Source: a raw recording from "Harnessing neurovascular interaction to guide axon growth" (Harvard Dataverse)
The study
The authors grow microvessels from human brain endothelial cells (hCMEC/D3, unlabelled) and GFP-labelled human brain pericytes in collagen/hyaluronan hydrogels in microfluidic devices, and study their alignment, barrier function and relation to axons. No neurons or axons are described in this assay.

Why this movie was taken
It is one of many fields from the barrier assay, in which 4-kDa FITC-dextran is perfused through the gel, outside the vessels, with or without thrombin. Here the file name gives a high-hyaluronan gel, static (read as grown without flow), with no thrombin named; culture day 5, cells and dye are inferred from the paper. A single confocal plane is shown in grey (488 nm): GFP (bright cells) and dextran (diffuse) share the channel, and dye-excluding cells or lumens look dark. 39 frames, 92.6 s apart, 0 to 58.7 min; 0.82 µm per original pixel (1024 px, shrunk to 768 and smoothed); fixed contrast, gamma 0.7. Time 0 is frame 1; perfusion onset and pump rate are unrecorded. The view changes abruptly at frame 5 (inferred sample or focus shift). Frames are not registered, so drift can move cells or take them out of the plane. The field need not contain a lumen.

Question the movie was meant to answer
How does dextran fluorescence inside any vessel lumen compare with that in the surrounding gel over time?

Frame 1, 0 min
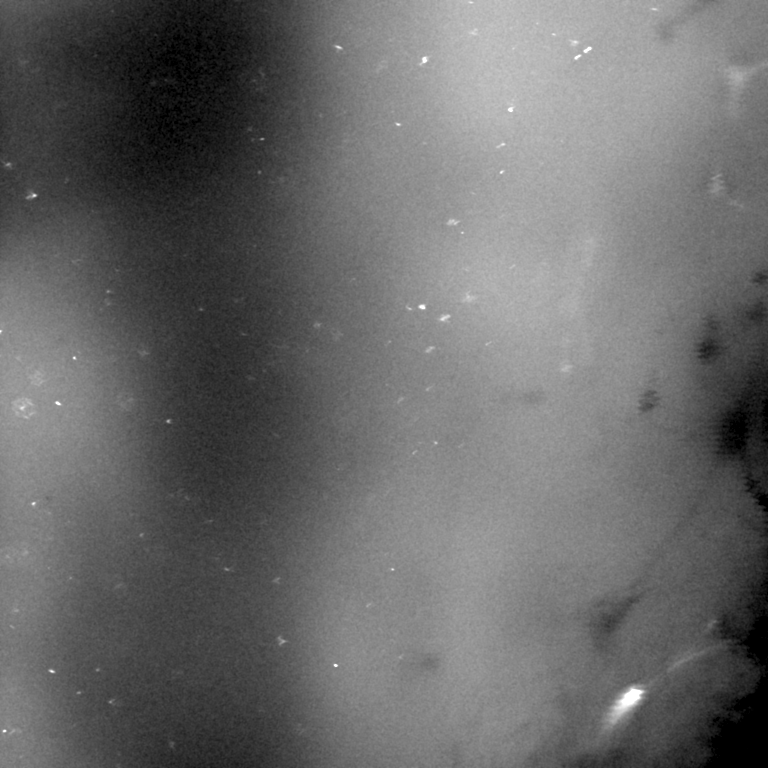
Human brain endothelial cells in this collagen/hyaluronan gel can assemble into tubes, sealing their borders with junctions, while pericytes settle on the outer wall and, in brain vessels generally, help tighten it. Here the 4-kDa dextran is supplied outside the vessels, so the test is inward: an intact lumen should stay darker than the gel, and leaky junctions should let it fill. Thrombin, known to open endothelial junctions through PAR1 and actomyosin contraction, is not named here, so this is probably a baseline field.

Tracer has probably already entered much of the matrix, since diffuse signal surrounds several small dark bodies, one with a tapering extension; these are probably unlabelled endothelial cells excluding dye. A very bright elongated cell with a thin, curved process is probably a GFP pericyte, stretched along the border of a much darker region at the edge of the field. That region could be a dye-excluding vessel or cell mass, or simply gel not yet reached or out of plane. The broad dim band on the opposite side has soft margins and no visible wall, so uneven dye or out-of-plane shadowing is likelier than a lumen. With no lumen clearly outlined, barrier function cannot yet be judged.

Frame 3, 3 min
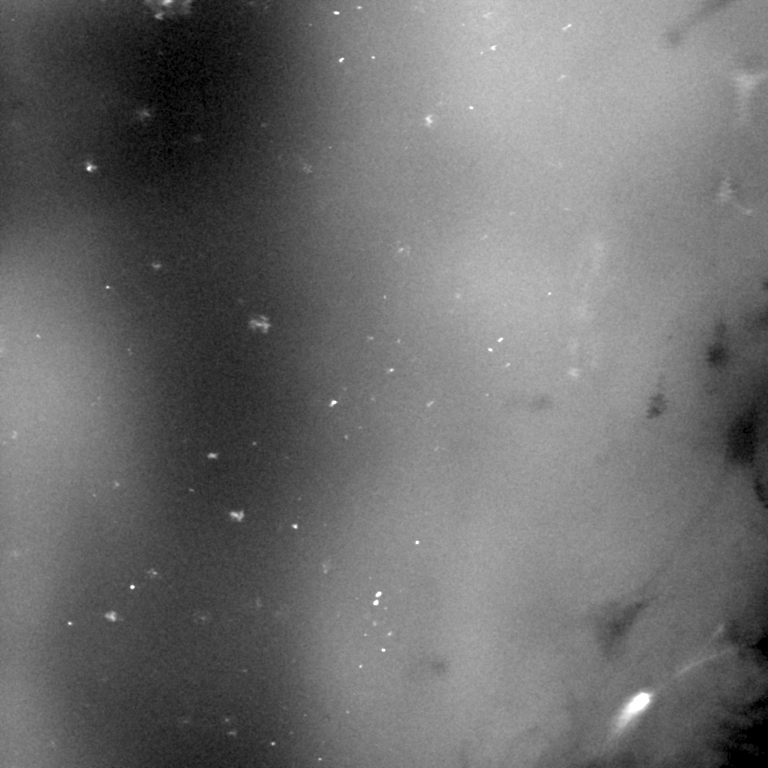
Dextran is still entering the cell-rich gel. Over these three minutes its signal rises by roughly a tenth around the anchored cells and by about a third beside the bright pericyte, while the dim band hardly changes. The dark region beyond the pericyte lightens in place: at a fixed distance from that cell it turns from black to dark grey, so drift alone does not explain its shrinking. Gel that dye is only now reaching, in or near the plane, is likelier there than a sealed vessel.

The cells keep their arrangement and shape. The pericyte, its thin process and the neighbouring dark bodies all move in the same direction by about 10 µm, so sample or gel drift explains this better than migration. The tapered dark cell keeps about the same darkness relative to its surroundings, as expected if its membrane is intact, since 4-kDa dextran does not readily cross membranes and endocytosis is slow.

Meanwhile, the small bright particles are completely rearranged from frame to frame while the cells stay put. They are probably dye aggregates or debris carried in liquid, because a collagen/hyaluronan mesh should hold particles this size. Much of the field away from the cells may therefore be, or lie beside, a perfused fluid space. No lumen is defined, so leakage remains untested.

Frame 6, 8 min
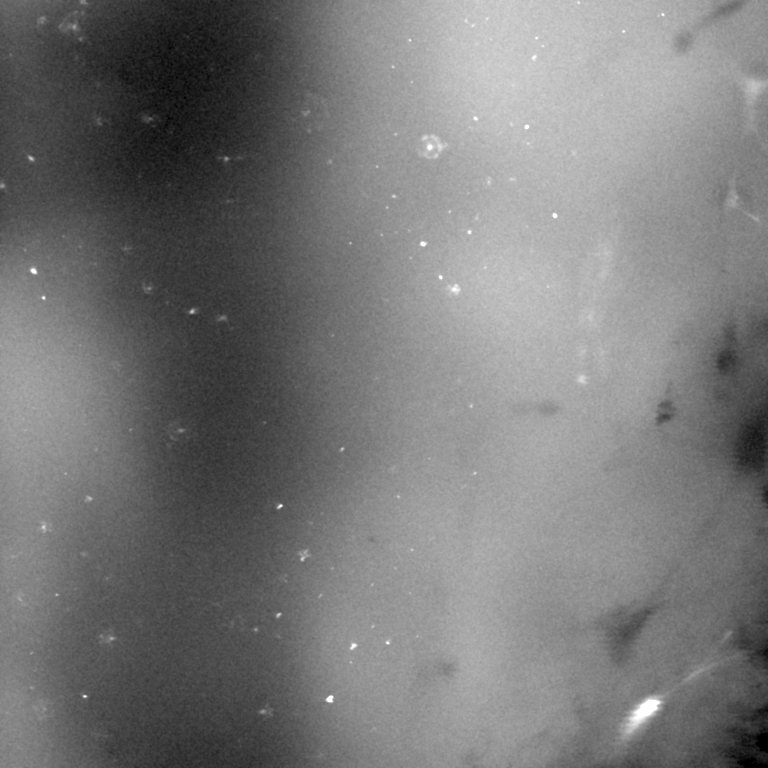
Dextran continues to load the gel over these five minutes: its signal around the cells rises by about another tenth, and the darkest areas at the cell-rich edge keep lightening. The dim band brightens too, with no front moving into it and no wall appearing. Its margins also stay where they were while the cells shift together by about 12 µm, so the band does not belong to the drifting, cell-bearing gel. A fixed shadow from the device or from material out of plane is therefore likelier than a vessel. Particles still change from frame to frame, which fits liquid moving beside that gel.

The cells hold their positions relative to one another during this shift, so no migration is shown. The tapered dark cell stays equally dark relative to the rising gel, consistent with an intact membrane. Two faint cells near the cell-rich edge show clearer branches and thin processes. They are probably GFP pericytes, dimmer than the bright elongated one because they express less GFP or lie off-plane. Their outlines were serrated by scan disturbance minutes before, so a steadier scan explains the change better than outgrowth.

The dark areas at that edge are partly leaving view and fill in step with the nearby gel, so they cannot be read as sealed lumens.

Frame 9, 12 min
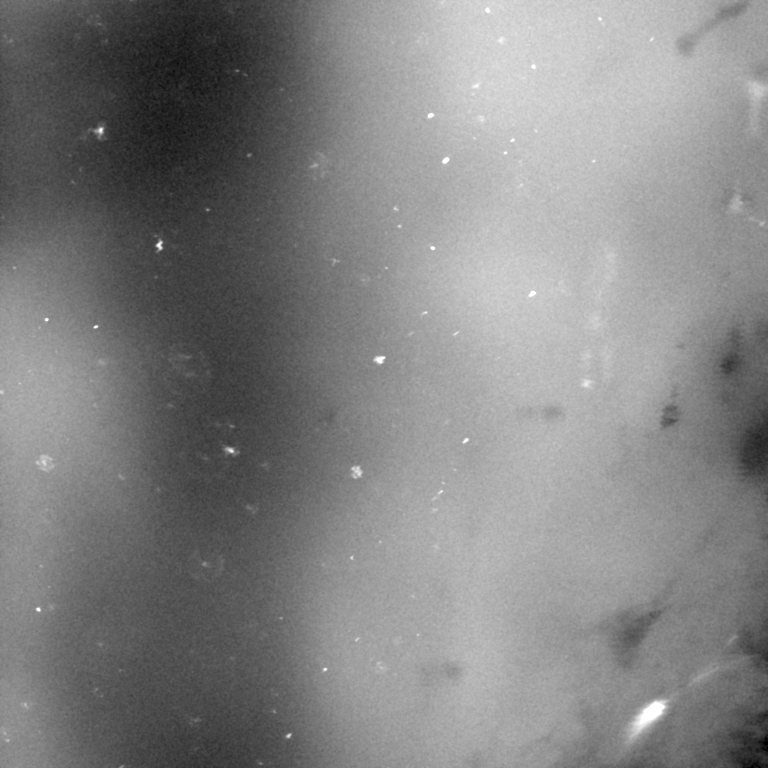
Dextran loading continues at full pace: the signal in the gel around the cells rises by about 14% in under five minutes. The dim band rises with it and keeps about a quarter of the brightness of the open gel, and the dark edge areas also lighten, so the whole field is filling without a visible front. Bright particles keep turning over within the dim band as well as outside it, some sharp and others blurred into rings, so they probably lie at several depths in moving liquid. If the sharp ones are in the imaged plane, liquid reaches the band, which argues against a sealed lumen: a barrier to 4-kDa dextran should also stop much larger aggregates. Shadowing from material above or below the plane remains the better guess.

The cells shift together by about 5 µm, again sample drift. One unlabelled cell near the edge is now seen more fully as two rounded ends joined by a thin bridge, probably a stretched endothelial cell, or two linked cells, still excluding dye. The faint probable pericytes look a little less crisp, as does the tapered cell, which fits a slight focus change rather than retraction. The dark edge areas have no visible wall, so their lightening shows dye arriving at or near that edge but not a leaking vessel.

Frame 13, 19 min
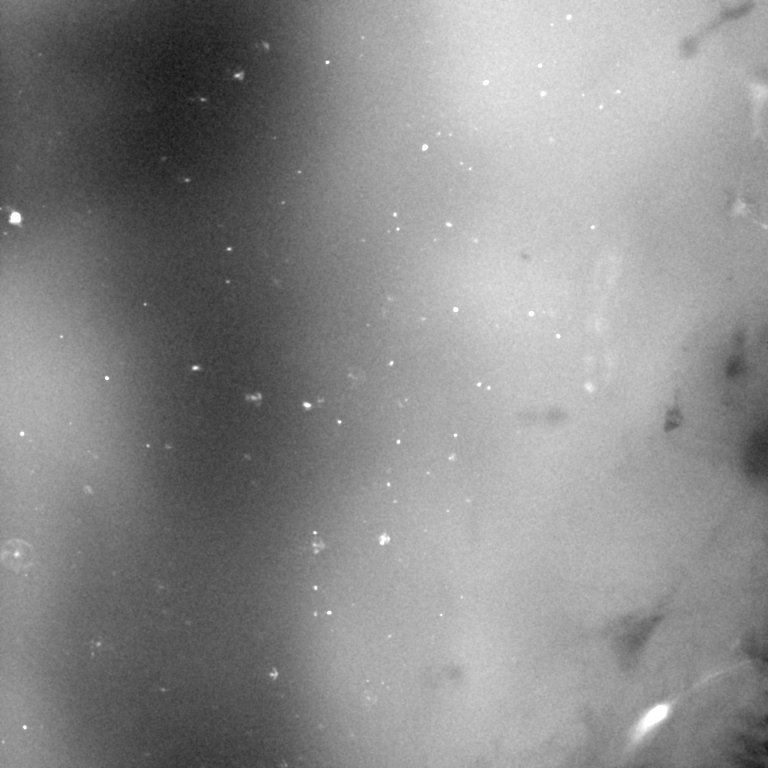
Dextran keeps accumulating in the gel, by about 9% over these seven minutes and so more slowly than before. The dim band gains in the same proportion and keeps about a quarter of the brightness of the open gel, and that constancy is informative. Free 4-kDa dextran (about 150 µm²/s in water [PMC3821608]) should diffuse across tens of micrometres in well under a minute and across a band this wide in minutes, so without a wall or continual dilution a real concentration difference should have faded. A band that dims a rising signal by a fixed fraction behaves like optical shadowing over dye-filled liquid, not like a vessel lumen. Sharp particles still come and go within it.

Small, blurred dye-excluding spots also appear briefly out in this region, one at 12 min and another now. They are probably loose unlabelled cells or debris carried past, unlike the anchored cells.

Those anchored endothelial-like cells still exclude tracer, and they and the pericytes keep their shape, moving together by only about 5 µm, again mainly sample drift. The dark edge areas lighten in step with the gel beside them, but without an outlined wall this is not leakage, and barrier function remains untested.

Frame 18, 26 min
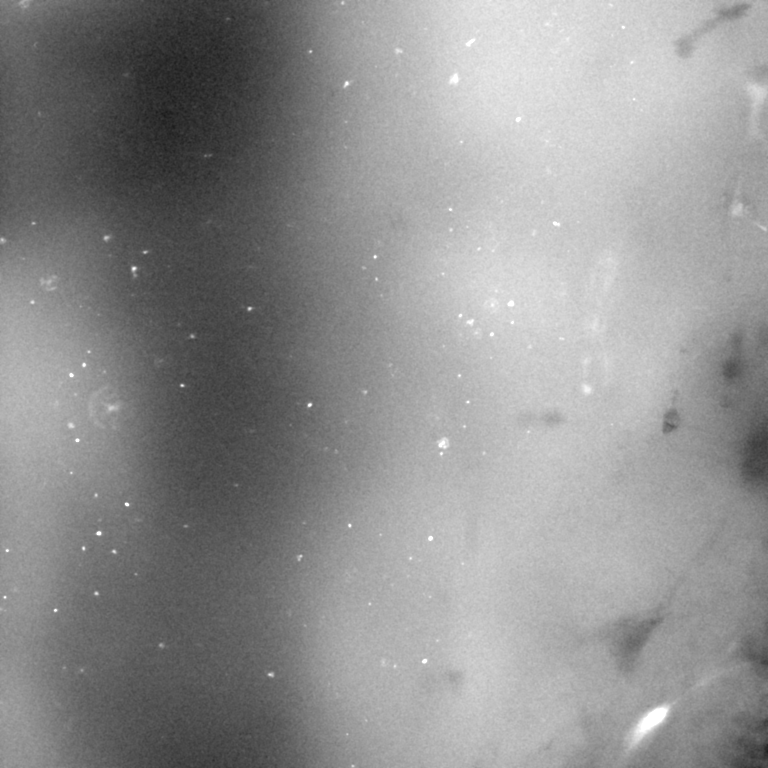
Dextran loading slows as the open gel approaches its final level, rising only about 5% over these seven minutes, while the cell-rich edge still gains about 12%. That edge therefore fills somewhat later. The dim band rises in proportion and particles still turn over inside it, so shadowing remains the better reading.

The anchored cells clarify the layout. Two blurred dark bodies within the particle-rich zone stay in place and shift only a few micrometres, much as the others do, so they are probably unlabelled endothelial cells held in gel slightly off-plane. Gel and moving liquid therefore probably overlap in depth here. The small dark spot among them at 19 min is gone within one frame, as expected of something carried past.

A faint, broken pair of lines, roughly 20 µm apart and over 100 µm long, also keeps its place among the cells. It could be the edges of a thin, off-plane GFP pericyte or a small tube, but its interior is no darker than the surrounding gel, so it shows no dye exclusion.

The pericyte's curved process dims slightly against the brighter gel and a small endothelial-like cell looks more compact; slight focus change and a steadier scan could explain both.

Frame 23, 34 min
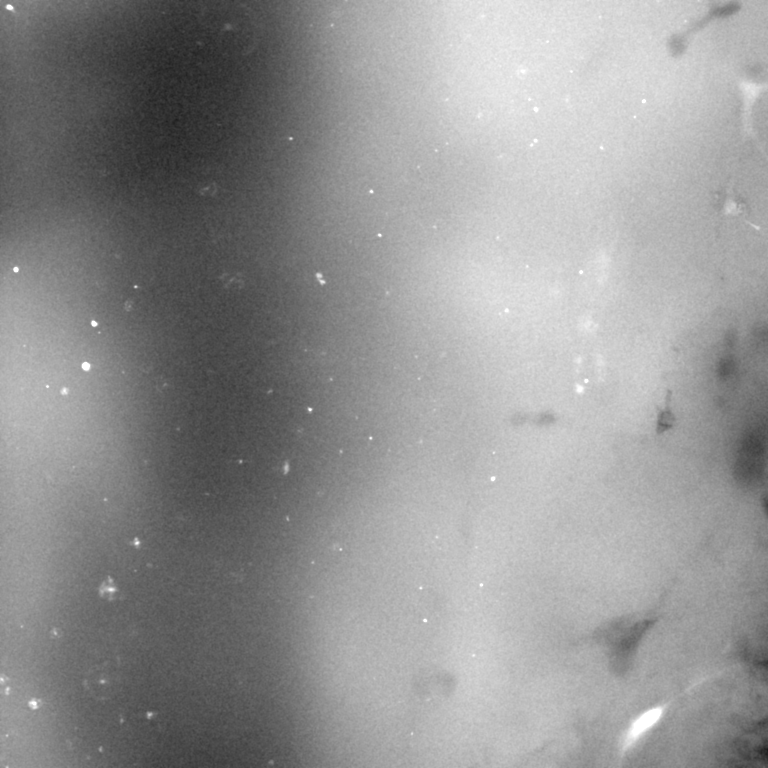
Dextran in the open gel has nearly levelled off, while the cell-rich edge still rises by about 7%. Drift of about 6 µm brings more of that edge into view. One dark area there is now seen almost whole as a blurred oval, roughly 40 by 80 µm, with slightly brighter dextran-filled gel just coming into view on its far side. It is therefore probably a bounded dye-excluding object and not simply gel that dye has yet to reach. It could be a clump of unlabelled endothelial cells or a small lumen cut obliquely, but with no sharp wall I cannot choose. It lightens by almost the same amount as the gel beside it. Dye above or below it, blur, or dye entering it could each do that, so this is not evidence of leakage.

The two dye-excluding bodies lying among the particles now look more distinctly lobed, and the paired lines keep their spacing, with their bright spots slightly clearer. A small focus shift explains these changes better than remodelling. Particles still turn over throughout the dim band, whose gradient persists. Barrier function remains untested.

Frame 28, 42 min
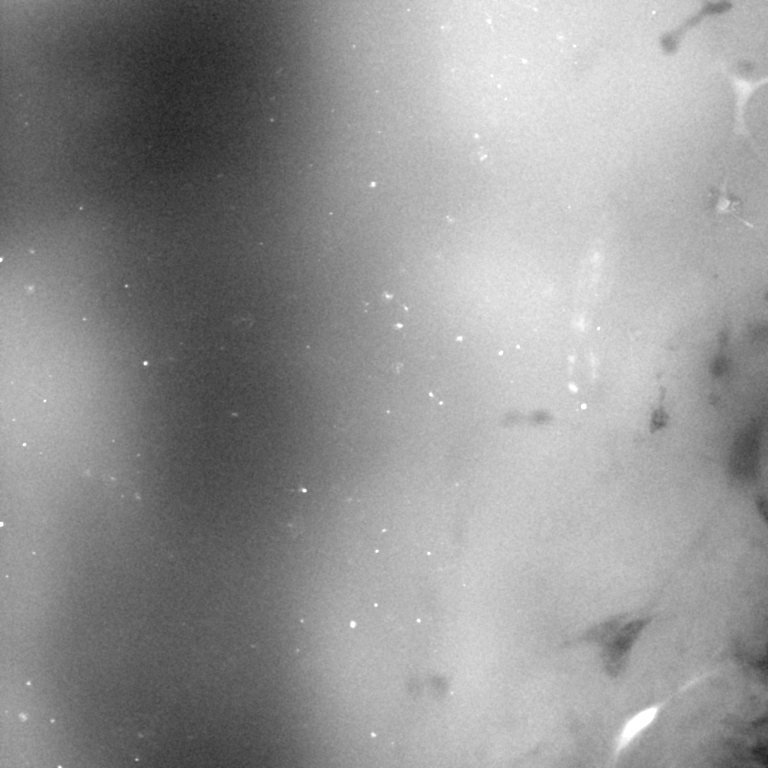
The tracer and cells remain in steady state: over these eight minutes the dextran gradient neither flattens nor advances, and particles in the dim band are replaced between frames 1.5 min apart, so liquid still seems to be moving there.

The cells shift together by about 8 µm, again drift, bringing the oval dye-excluding body fully into view. Dextran surrounds it and its interior shows no clear brightening, but its margin is still too soft to separate a lumen from clumped endothelial cells.

The branched pericyte near it and the tapered endothelial-like cell show their processes more crisply, which slight refocusing explains better than outgrowth. The paired lines also sharpen into two beaded rows about 25 µm apart. A bright spot at their end travels with them through the interval, so it is attached, perhaps as GFP-rich pericyte material or trapped dye aggregate. The space between the rows is still no darker than the gel, so this structure shows no barrier to dextran.

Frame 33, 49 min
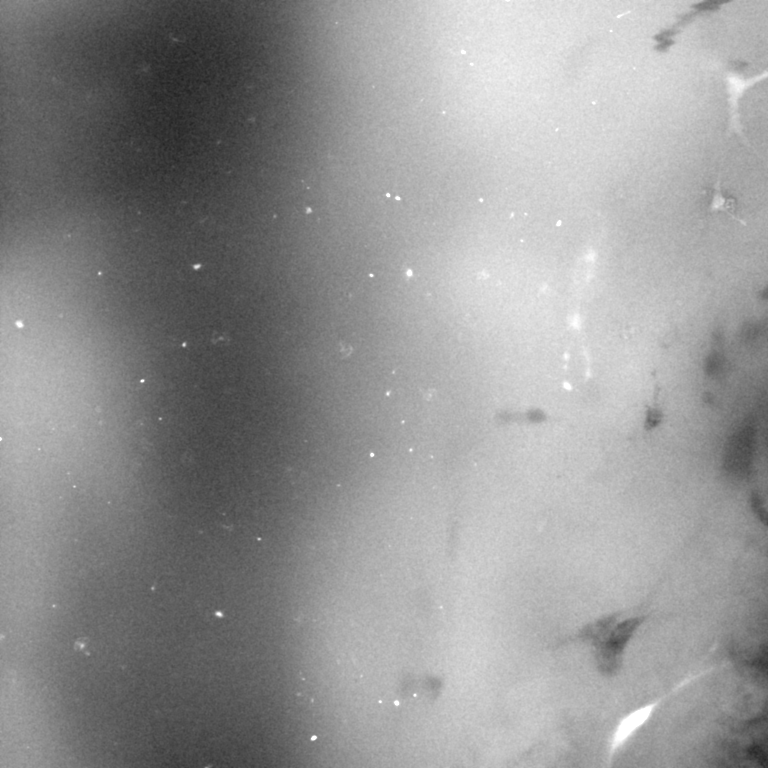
The tracer and cells remain in steady state: the dextran pattern holds, particles keep turning over within the dim band, and the oval dye-excluding body shows no clear inward filling. The cells shift together by about 7 µm, again drift, while the edge shows several separate dark bodies with dextran-bearing gel between them. They are probably endothelial cells or clumps, since no continuous vessel wall joins them.

The stretched endothelial-like cell acquires a jagged outline late in the interval. Nearby particles are drawn out or kinked at the same time, so movement during scanning explains it better than blebbing or retraction.

The two-lobed dye-excluding bodies look more joined, and a faint, narrow dark streak between them becomes clearer while moving with the cells. It is probably an off-plane endothelial process gaining focus. The branched pericyte also sharpens, and the paired rows now curve toward each other at one end. That fits the outline of a single cell or a tube end, but dextran signal between the rows still matches the gel, so barrier function remains untested.

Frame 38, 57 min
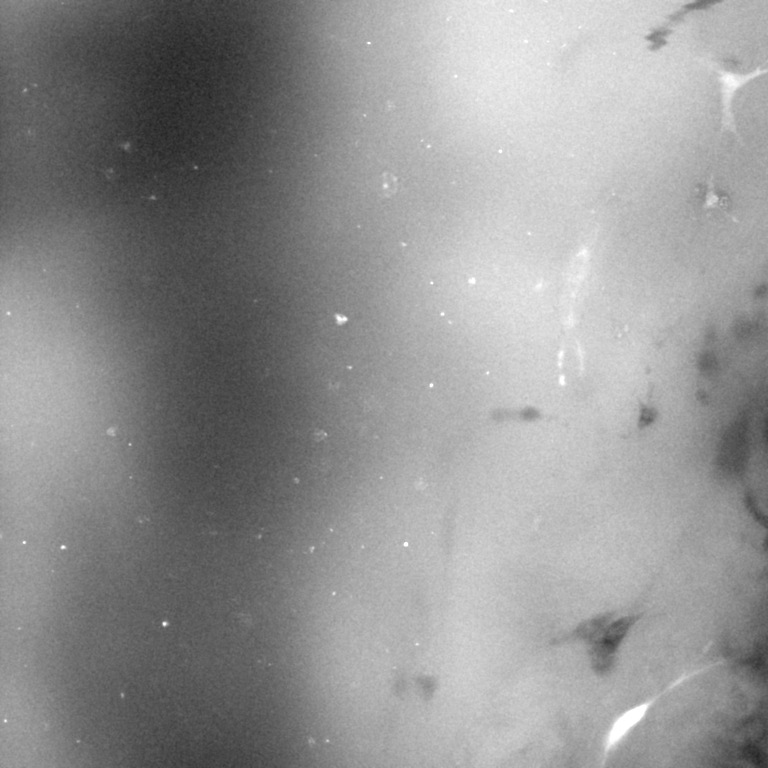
The tracer and cells remain in steady state as recording nears its end. The dextran gradient holds, particles keep turning over in the dim band, and the oval body shows no clear filling. The cells shift together by about 7 µm, again drift, exposing more of a narrow, curved dye-excluding band beside the oval. This could be a bent endothelial cell or a fragment of vessel wall, but it encloses no visible lumen.

The paired rows now resemble a pinched, tapering outline, and their apparent closure at one end comes and goes. Since the upper part's interior is at least as bright as the gel, a thin GFP pericyte seems likelier than a dye-excluding tube.

The stretched endothelial-like cell changes outline from frame to frame, almost smooth at 52 min and jagged again at 54 and 57 min. An edge that recovers within a minute or two and then breaks up the same way fits repeated scan disturbance, not blebbing or a genuinely irregular membrane. After nearly an hour, the cells still exclude dextran, but this shows intact membranes, not a tested vessel barrier.

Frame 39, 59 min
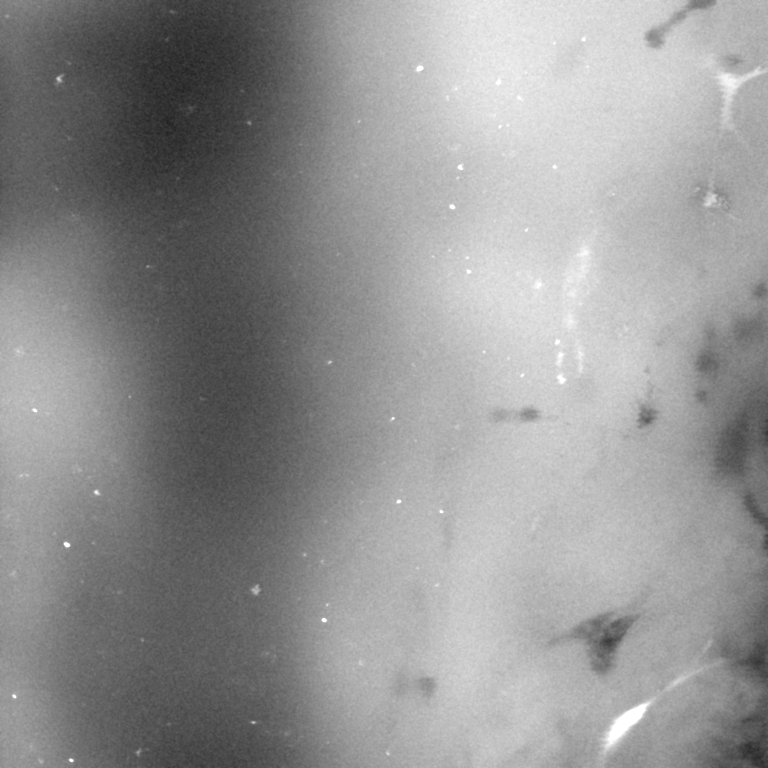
The tracer and cells end the recording in the same steady state. In these 93 seconds the dextran gradient does not flatten or advance, the oval body shows no clear filling, and the anchored cells barely move, while almost every free particle is replaced, including those in the dim band. Liquid therefore probably still moves beside or over a stationary gel.

The stretched endothelial-like cell again shows two smooth, rounded ends joined by a thin bridge, much as at 12 min. At the same moment the branched pericyte, the granular bright cell beside it, the small endothelial-like cell and the oval all gain comb-like edges. Unrelated cells do not change shape together within a minute and a half, so scan disturbance that affects different parts of different frames explains both changes, not blebbing or retraction.

Over the hour, dextran loaded the gel and then levelled off, the cells kept excluding it, and none visibly migrated or remodelled. Cells far apart along the cell-rich edge did separate by up to about 15 µm, in order of their position, as expected if the gel itself stretched slightly. No lumen was ever outlined, so this field supplies no lumen-to-gel comparison: it supports neither a tight barrier nor a leaky one.

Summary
Dextran supplied outside any vessels loads the collagen/hyaluronan gel for about half an hour and then levels off. Its signal around the cells rises by about 60%, is halfway by 10–14 min over most of the field, and is within a tenth of its plateau by about 25–35 min. The rise is almost simultaneous across 800 µm, with no travelling front. Dye therefore probably arrives from nearby liquid above or below the plane, or its source was still gaining concentration, rather than diffusing across the field. Four neighbouring or related fields without thrombin also brighten. Black areas at the cell-rich edge turn grey even after cell movement is allowed for. The cells drift smoothly, with no jump near 6 min.

Tapered and two-lobed unlabelled cells, probably endothelial, remain darker than their surroundings throughout. The tapered cell stays near 65% of the nearby gel signal while the gel fills, as expected of an intact cell with some out-of-plane dye. GFP pericytes keep their places. Slow focus drift blurs the cells until about 20 min and sharpens them later, so crisper processes at 49–59 min are not outgrowth. Particles keep turning over in probable liquid, including within the dim band. The middle and lower band keep nearly constant fractions of the gel signal after the first minutes, and the band does not follow the drifting cells, so it is probably a fixed shadow.

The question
This movie does not answer the lumen question, because no frame outlines a lumen with a continuous wall. It does show the gel side: dextran rises fastest in the first 12–14 min, slows by 26 min, and is nearly flat after 34–40 min.

The best candidate, the oval body at the cell-rich edge, is near-black at 0 min and grey from about 26 min. Its signal is near zero at first, reaches about 40% of the adjacent gel by 19–26 min, and then stays near 45%. The tapered cell shows no such relative gain while the gel fills. Leakage, later-arriving out-of-plane dye and a black-level offset in the display could each explain it. A smaller blurred dark body nearby gains similarly, favouring an effect of that whole edge. Neither a tight nor a leaky barrier is supported.

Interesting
1. The cell-rich edge fills slightly later than most of the open gel, by about 2–5 min at half-rise and 5–10 min near the plateau. Cells or dense hyaluronan may slow tracer entry, though distance from the source or depth could do the same. Confidence is moderate for the lag and low for its cause. Registered z-stacks from perfusion onset, with cell-free and hyaluronidase-treated gels, would test this.

2. From 49 to 59 min a very faint process seems to run from the branched pericyte to the small, granular bright cell beside it. It could be pericyte–pericyte contact, or two processes overlapping in depth. I am fairly confident of each cell's own process but not of contact. High-resolution stacks with a membrane label, then photobleaching one cell to test for GFP exchange, would help.

3. The paired beaded rows, clearest at 49–59 min, could be a thin or fragmenting pericyte, or GFP material along a small tube. A dye-excluding tube seems unlikely because the interior is as bright as the gel, but confidence is low. CD31 and pericyte staining, a viability dye and a second-colour dextran would separate these.

